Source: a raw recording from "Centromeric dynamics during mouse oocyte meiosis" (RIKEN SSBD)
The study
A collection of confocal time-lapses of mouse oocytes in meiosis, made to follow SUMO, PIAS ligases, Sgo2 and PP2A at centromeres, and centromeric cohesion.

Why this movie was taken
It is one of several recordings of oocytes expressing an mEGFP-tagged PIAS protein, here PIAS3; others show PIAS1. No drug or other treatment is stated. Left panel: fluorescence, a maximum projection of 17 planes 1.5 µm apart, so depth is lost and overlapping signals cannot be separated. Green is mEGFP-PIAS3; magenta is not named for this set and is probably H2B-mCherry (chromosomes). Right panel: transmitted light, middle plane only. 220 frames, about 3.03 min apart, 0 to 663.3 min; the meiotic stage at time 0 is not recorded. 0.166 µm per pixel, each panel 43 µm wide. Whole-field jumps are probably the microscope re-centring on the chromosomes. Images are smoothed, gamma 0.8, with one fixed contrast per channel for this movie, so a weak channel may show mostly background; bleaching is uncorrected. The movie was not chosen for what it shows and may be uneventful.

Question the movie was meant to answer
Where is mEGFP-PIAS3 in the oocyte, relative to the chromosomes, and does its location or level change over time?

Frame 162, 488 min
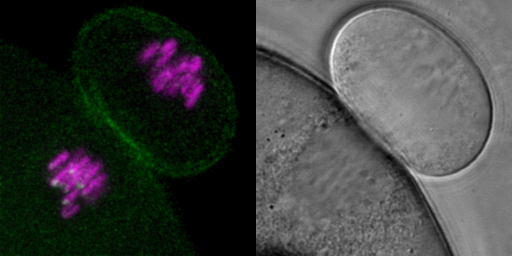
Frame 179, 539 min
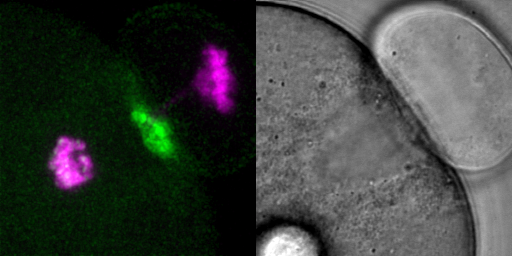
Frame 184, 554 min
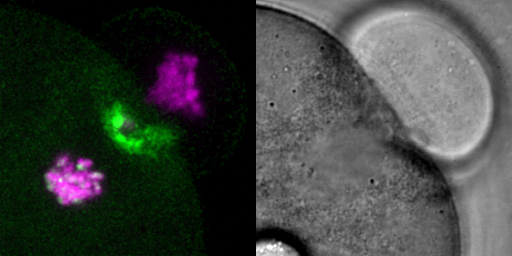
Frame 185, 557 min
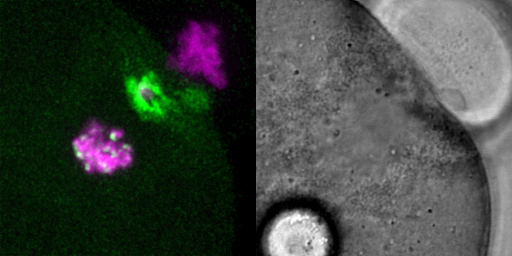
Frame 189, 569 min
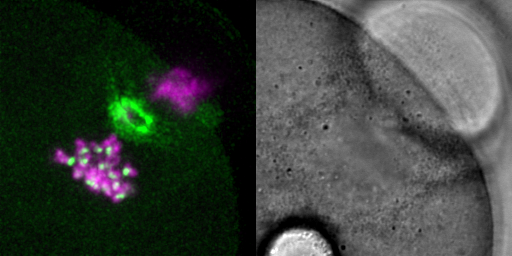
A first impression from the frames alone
PIAS3 binds meiotic chromosomes late: undetected through prometaphase I, it forms bright end-of-dyad foci in early meiosis II and then fades. Seen: bivalents show no clear PIAS3 enrichment for hours after nuclear breakdown. Weak foci appear on the plate from about 448 min, brighten after anaphase I, become a dozen or more sharp foci by about 569-572 min, and dim after 633 min while H2B and cytoplasmic signal hold. On protruding dyads the focus sits at one inward end. Established: mouse chromosomes are telocentric, so centromeres lie at chromosome ends. Inference: PIAS3 probably loads on centromeres as meiosis I ends and is partly released once dyads are gathered. It could therefore supply SUMO ligase activity as centromeric cohesion protection is reset between divisions. The strongest alternative is concentration: cytoplasmic PIAS3 rises throughout, so foci may become visible only above a threshold. The late fall without a cytoplasmic fall argues against concentration alone.

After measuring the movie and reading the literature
PIAS3 spots brighten around anaphase I
In the one PIAS3-expressing mouse egg cell filmed through its first division, spots of this tagged SUMO-attaching enzyme brightened on the chromosomes as they separated, lay near one end of the few chromosomes that could be measured, and later partly faded, but a second cell already carried weaker spots long before dividing.

After the first meiotic division, sister chromatids must stay joined at their centromeres. The question is when the SUMO ligase PIAS3 arrives there.

First, what could not be tested or went against the claim. No marker shows centromeres, no movie shows mEGFP alone, and only one PIAS3 oocyte was filmed through anaphase. In a second, L5, weak spots sit on chromosomes through meiosis I: 32-34 per frame early and 12-23 later, where cytoplasm predicts almost none. They are not shown to be centromeric and may include H2B bleed-through, but 'undetected until late' cannot be a general statement. In PIAS1, one dividing oocyte of two repeats the rise (L11); the other, L12, is too noisy to show foci.

What holds is the steep rise in this cell. The plate splits between frames 157 and 159. Median spot height goes from 28 to 47 between frames 159 and 160 and spot number from about five to thirteen by 163-167. Cytoplasmic signal stays at 12.2-12.7, so rising expression does not explain the onset. PIAS1 oocyte L10, which does not divide, agrees: its cytoplasm rises tenfold without bright foci, though weak ones could be missed. The rise does not start sharply at anaphase. It creeps up beforehand here, and L11 shows 13-18 spots at frames 157-170, with its plate still intact at 164. 'Around anaphase I' is the fair wording.

Position was tested against a control. In 18 fits of rod-like dyads the green peak lies in the outer quarters in 13, and in 10 of 10 when the peak is bright; the H2B peak does so in 2 and 0. These are repeated views of a few dyads. Because mouse chromosomes are telocentric, the spots are probably centromeric, which is inference.

The fade is partly supported. The large drop around frames 193-195 coincides with dimmer H2B and may be geometry, since a maximum projection brightens compact, overlapping chromosomes. A smaller decline at 208-220 occurs with steady H2B, clear in mean signal but noisy per spot. Without depth data, loss from chromosomes is only likely. Projection cannot easily explain the onset: spot brightness relative to H2B doubles while H2B is not brighter.

The core finding is probably the source paper's own. PMC12436617, the nearest paper I opened, credits Ding et al. 2018 with showing that PIAS is needed for cohesin maintenance after anaphase I. I could not open Ding et al. Any role in cohesion is untested here. What may remain is PIAS3's later fade and its weak meiosis I spots, one oocyte each.

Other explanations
1. Rising expression crossing a threshold, ~5% for the onset. Against: cytoplasm flat at 12.2-12.7; L10 (PIAS1, undivided) goes from 7 to 74 with 0.8-1.9 spots per frame after frame 100. Limit: only spots above about 100 units are detectable there, so weak foci could be missed.
2. Already bound in meiosis I but spread out or hidden by noise, then made visible by compaction or overlap in projection, ~15% for the onset. For: L5 spots, and higher noise in this movie. Against: focus/H2B rises 0.19 to 0.41 by 163-167 although H2B brightness is not higher (137 to 124). It probably contributes to the 189-192 peak and the fall after it.
3. H2B bleed-through, ~1% for bright foci: green peaks lie off the H2B peak in 10 of 10 bright fits. It may explain part of the meiosis I excess, especially late L5 (pixel correlation ~0.7); not early L5, where green falls while H2B rises.
4. GFP or fusion aggregates, ~5%: mEGFP alone not available.
5. Late fade from bleaching or depth: flat H2B and cytoplasm argue against, but no z-data and large frame-to-frame swings leave it open.

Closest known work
Nearest opened: PMC12436617 (passages). It attributes to Ding et al. 2018 a PIAS/SUMO requirement for pericentromeric cohesin after anaphase I. Same: ligase family, cell type, stage. Different: the passages read contain no PIAS imaging or timing. Left as possibly new: only the partial later fade of PIAS3 (1 oocyte) and weak PIAS3 spots in meiosis I (1 oocyte).
Ding et al. 2018: no PMC id found, not opened; probably the source and the same claim.
PMC8206635 (opened in passages): review citing SUMO2/3 in the centromeric region in meiosis I and II; SUMO, not PIAS3.
PMC11496499 (opened in passages): SUMO-2/3 on oocyte chromatin with Aurora B; no PIAS timing in the passages.
PMC9194678 (opened in passages): SUMO at pericentromeric heterochromatin in growing and GV oocytes; compatible with the nuclear PIAS3 bodies in L6.
PMC5222697 (abstract only): PIAS homologue GEI-17 at the ring complex of worm oocytes; different site and stage.

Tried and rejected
My first draft said 'one end of most visible chromosomes' and 'anaphase-triggered'. Both were withdrawn after a check: only a few dyads can be measured, and the rise begins before separation in L11 and weakly here. Absolute green levels were not compared between movies, because each has its own contrast; the noise-scaled spot detector is likewise more sensitive in L5 (low noise) than here, so L5 counts show presence, not relative amount. The first dyad fits used an H2B-only mask that could cut off a green tip; they were repeated with a combined mask and an H2B control. Mask statistics near frames 186-192 can be affected by the bright green structure between the cells, so local spots on the egg set were used. L12 fails to show foci, but its noise means only very bright ones could be detected; it is counted as a non-repeat.

